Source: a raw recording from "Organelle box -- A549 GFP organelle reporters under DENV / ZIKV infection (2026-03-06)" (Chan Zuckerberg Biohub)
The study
Live A549 human lung adenocarcinoma cells, each well carrying one of six GFP-tagged organelle markers, were imaged in 3D every 6 h on a spinning-disk confocal in Dengue-infected, Zika-infected and two uninfected replicate wells.

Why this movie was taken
It is one of 9 fields from the Dengue well (C6) for the PEX3 marker; 8 Zika fields (D6) and 17 uninfected fields (A6, B6) share its layout and contrast. The collection allows an organelle to be compared across infection conditions; this field was not chosen for what it shows. Left panel: GFP-tagged PEX3 (peroxisomes), a maximum projection that may not span the whole cell depth, reduced in size, gamma 0.7, brightest parts may saturate. Right panel: label-free phase of the same field, one plane, reconstructed from brightfield. 0.353 µm per pixel. Four frames, 0, 6, 12 and 18 h after the first; filming began a few hours after virus was added (exact delay and dose not given). No channel reports which cells are infected. Cells can move, divide or detach unseen between frames. Bleaching, drift and focus are uncorrected; fields of one well may overlap and are not independent replicates.

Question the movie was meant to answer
Do the amount, brightness or distribution of the PEX3 signal, and the cells' shape or number, change over 18 h in the virus-exposed well, and does any change differ from uninfected wells?

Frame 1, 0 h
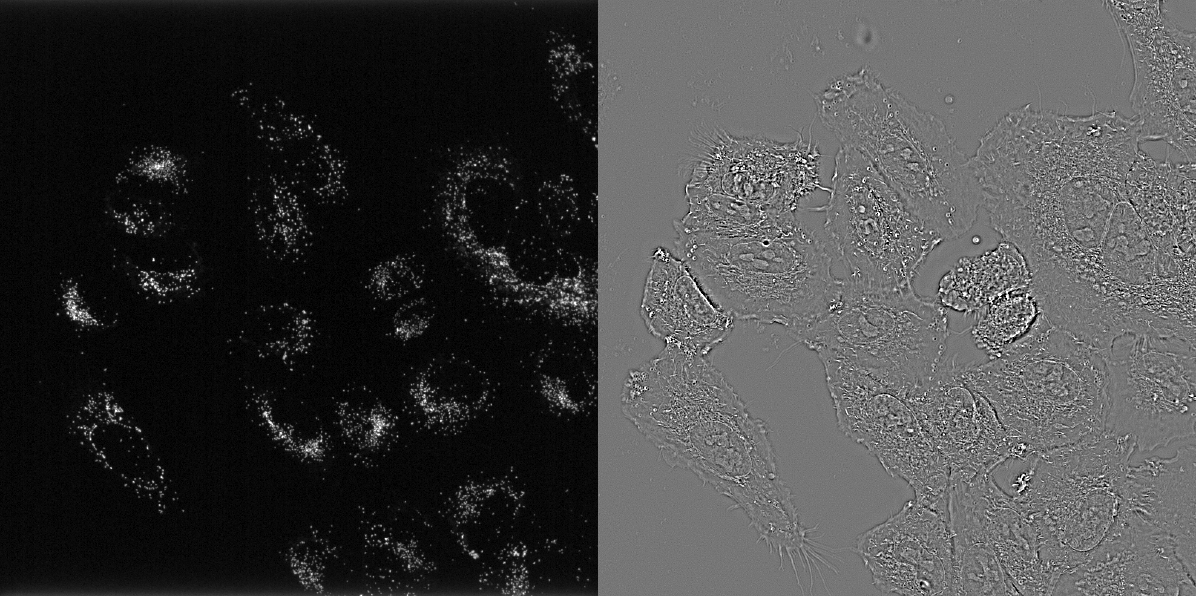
These A549 lung epithelial cells are tagged on PEX3, a peroxisomal membrane protein that docks PEX19 as it delivers newly made membrane proteins, so each punctum is probably one peroxisome or a tight group of them. Peroxisomes oxidise very-long-chain fatty acids, help make ether lipids, handle hydrogen peroxide and carry some of the antiviral adaptor MAVS. Dengue replicates on remodelled ER membranes, and in other work flavivirus capsid binds PEX19 and peroxisomes become fewer, with weaker interferon signalling. The experiment asks whether such a loss or rearrangement develops here.

At this first time point, already some hours after virus was added, the peroxisome population looks intact: most cells hold many separate puncta, spread through the cytoplasm around a signal-poor nucleus. Many cells concentrate them on one side of the nucleus, probably where microtubules converge, while the elongated cell at the island's edge carries a sparser ring. Abundance thus already varies between neighbours, and infection cannot be assumed to be the reason.

Most cells are flat and joined in an island with free edges, some bearing fine protrusions or retraction fibres. Two small, compact, high-contrast cells lie side by side and still contain distinct peroxisomes; they may be recent daughters, though stress-induced rounding is possible.

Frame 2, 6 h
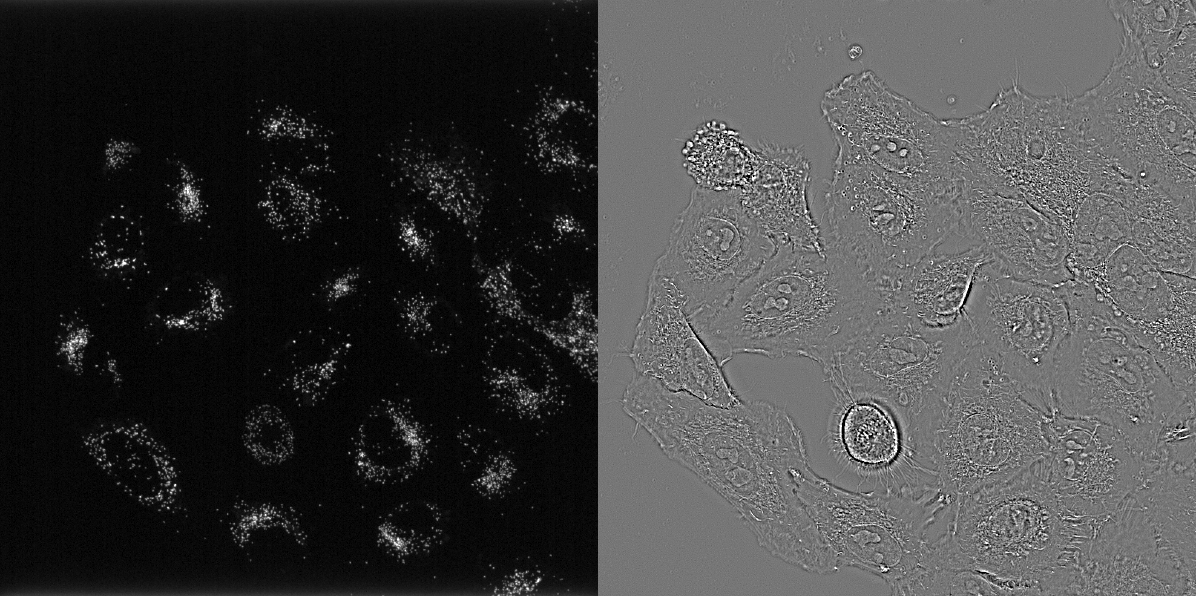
The epithelial island keeps migrating and spreading while holding on to its peroxisomes. Flat cells now fill much of the gap around the former compact pair, and the lower-left cell has broadened and met neighbours. The pair is no longer recognisable. Cells with tight PEX3 clusters lie near its old site, which fits daughters respreading, but six hours is too long to trace them.

Beside the remaining gap, one cell has rounded into a smooth oval held by radial retraction fibres. Its peroxisomes are separate and form a broad shell around a core about 7 µm across that holds almost none, a space probably occupied by chromosomes and spindle. This is probably mitotic rounding, although no chromosomes are resolved. In HeLa and HEK293 cells mitotic peroxisomes gather at the spindle poles (PMC2633614); no two polar clusters are visible here, so the cell may be at an early stage, seen end-on, or sharing out its peroxisomes by simple dispersal. At the upper-left edge, a knobbly, blebbed cell with a small PEX3 cluster looks more like stress or early death; virus is only one possible cause.

Several cells show compact juxtanuclear clusters and others open rings, so peroxisomes are being repositioned without any clear general loss. Cell turnover and movement could account for this without infection.

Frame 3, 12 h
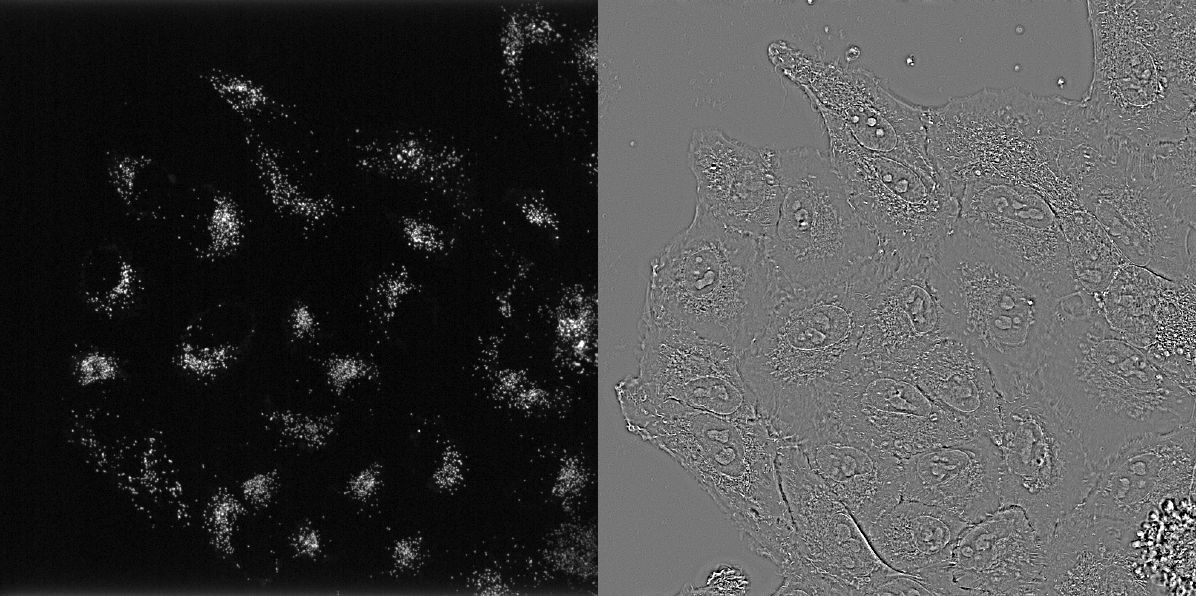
The island has closed its internal gap, and its interior cells now mostly hold peroxisomes in a compact cap beside the nucleus, with fewer open rings than at 6 h. The typical spread of one cell's PEX3 cluster falls modestly, from about 6.4 to 5.6 µm. Puncta remain numerous and separate, so the peroxisomes have been repositioned rather than clearly lost. Dynein-driven transport toward the microtubule-organising centre is a probable route; crowding, recent division or virus-driven ER remodelling could each favour it.

A strongly labelled cell at the right edge breaks this pattern: coarse, very bright PEX3 bodies now stand among its puncta, where the bright cell there at 0 and 6 h showed only fine ones. They could be clustered or enlarged peroxisomes, if this is the same cell.

The rounded cell has gone, and flat cells cover its site. Several neighbours there hold PEX3 clusters of comparable size, so daughters may be among them, but no pair can be singled out.

At the upper-left edge, a flat cell with a modest PEX3 cluster occupies the blebbed cell's place, so that cell probably respread, weakening my reading of early death. At the upper free edge, a cell has extended a long protrusion with peroxisomes ahead of its nucleus. A large, heavily blebbed cell at the lower right, with hazy PEX3 signal probably partly out of focus, is a stronger candidate for dying; its infection status is unknown.

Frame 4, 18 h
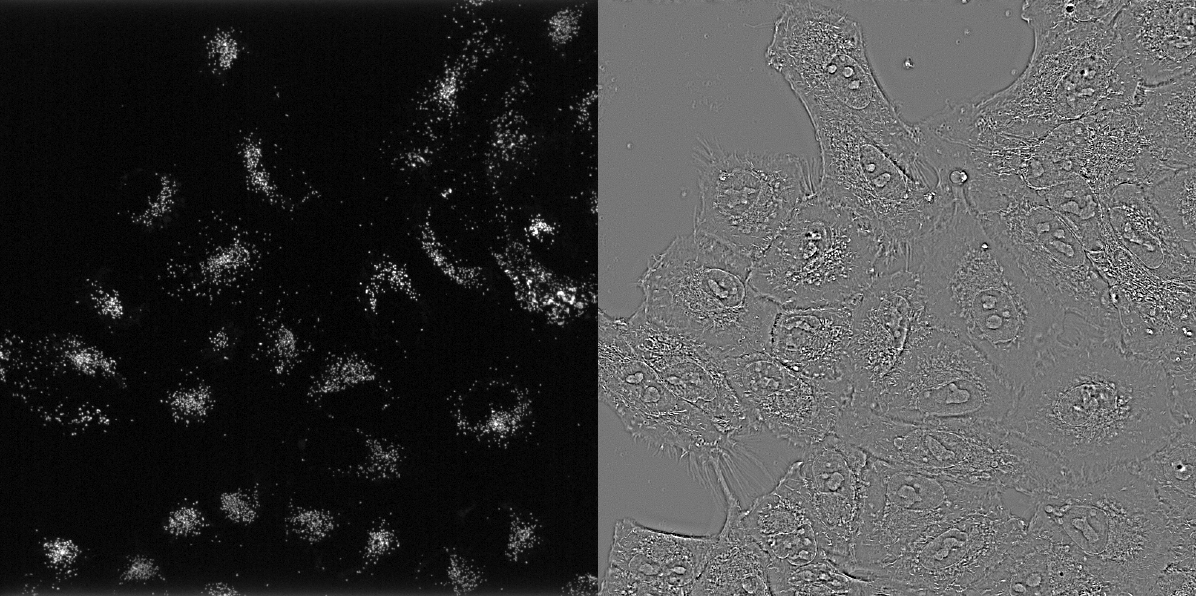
The monolayer keeps rearranging, and its peroxisomes are repositioned without a general loss. Along the outer margin, the upper leading cell has broadened its narrow protrusion into a flat lamella, with peroxisomes gathered ahead of its nucleus. Other margin cells bear comb-like fibres, and thin tethers bridge a lower-left gap, suggesting local retraction as neighbours pull apart.

The crowded cells along the lower part of the field keep tight juxtanuclear caps, while several other interior cells hold peroxisomes in crescents along one side of the nucleus, and one large flat cell has a dense focus joined to a ring. The tight caps at 12 h were therefore not a steady progression toward collapse. One small cell has fewer puncta than its neighbours, about 17 against 24 to 42, but each is as bright as theirs; a single cell cannot show virus-driven loss.

At the right, a strongly labelled cell still has coarse PEX3 bodies among separate puncta, probably clustered or enlarged peroxisomes; saturation could merge neighbours. Excess Pex3 clusters peroxisomes in yeast (PMC12238565), but infection or stress is also possible.

The blebbed lower-right cell is gone; detachment, migration or respreading remain possible. Only comparison with the uninfected wells can reveal a Dengue effect.

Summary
PEX3 sits in the peroxisomal membrane and helps receive new membrane proteins, so its puncta map where A549 cells keep the organelles that oxidise very-long-chain fatty acids and carry some MAVS. At 0 h, most cells held many puncta, as broad crescents, scattered fields or open rings around the nucleus. By 6 h the island had spread into much of its internal gap, and one cell had rounded on retraction fibres, its peroxisomes in a shell around an empty core, probably in mitosis. By 12 h the gap was closed, more cells crowded the field, and many interior cells held a compact juxtanuclear cap, while one strongly labelled cell showed coarse PEX3 bodies. At 18 h caps persisted beside crescents and looser arrays, while margin cells spread or pulled apart. Puncta stayed numerous in most cells throughout. Peroxisomes were thus repositioned, probably along microtubules, as cells migrated, packed together and probably divided. Two blebbed cells, at 6 and 12 h, suggested stress; a flat cell later occupied the first one's place, and the second's fate is unknown.

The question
Partly. Peroxisome distribution changes: the typical spread of a cell's PEX3 cluster is 6.7, 6.4, 5.6 and 5.9 µm at 0, 6, 12 and 18 h. There is no general loss or dimming: total PEX3 signal rises about 25%, and each cluster keeps roughly 40 resolved puncta, though saturation, focus and projection depth limit judgement of brightness. Visible cells rise from roughly 24 to 30, through division, immigration or both, with no widespread rounding or death by 18 h.

Four uninfected fields, two per well, look much the same. Their gaps close, total PEX3 rises 28 to 54%, and rounded or blebbed cells appear there too. Peroxisome clusters tighten similarly in one, slightly in another and not consistently in the other two. A second Dengue field shows almost no tightening. The repositioning is therefore not evidence of Dengue. Resolved puncta rise less in the two Dengue fields (7 and 16%) than in the uninfected ones (21 to 52%), but fewer cell clusters are added too, and puncta per cluster overlap. With one Dengue well and no infected cell identified, a weak or single-cell effect cannot be excluded.

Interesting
1. Peroxisomes gather beside the nucleus as the island fills in (0 to 12 h). Because a similar shift occurs in at least one uninfected field, crowding, division or altered dynein transport are likelier than virus. The shift is modest, its cause unknown. Test: measure PEX3 distance from the nucleus against local cell density in infected and uninfected wells, with viral antigen staining, then perturb dynein.

2. A strongly labelled cell at the right edge shows coarse PEX3 bodies at 12 and 18 h; the bright cell there at 0 and 6 h had only fine puncta, and is probably but not certainly the same. The brightest patches sampled in uninfected fields looked like dense groups of fine puncta instead. Excess PEX3, clustering, enlargement, stress or infection could explain this. Confidence is moderate that bodies are coarse, low on cause. Test: unsaturated super-resolution imaging with PMP70, catalase, PEX3 dosage and viral antigen.

3. The rounded cell at 6 h spreads its peroxisomes around an empty core without visible polar clusters, unlike the spindle-pole clusters reported in HeLa and HEK293 cells (PMC2633614), while one small cell at 18 h has few puncta of ordinary brightness. Stage or viewing angle could explain the first; uneven partitioning or peroxisome loss could explain the second. Confidence is low, and the two cells are not linked. Test: image divisions every few minutes with a chromosome marker and count peroxisomes per daughter.

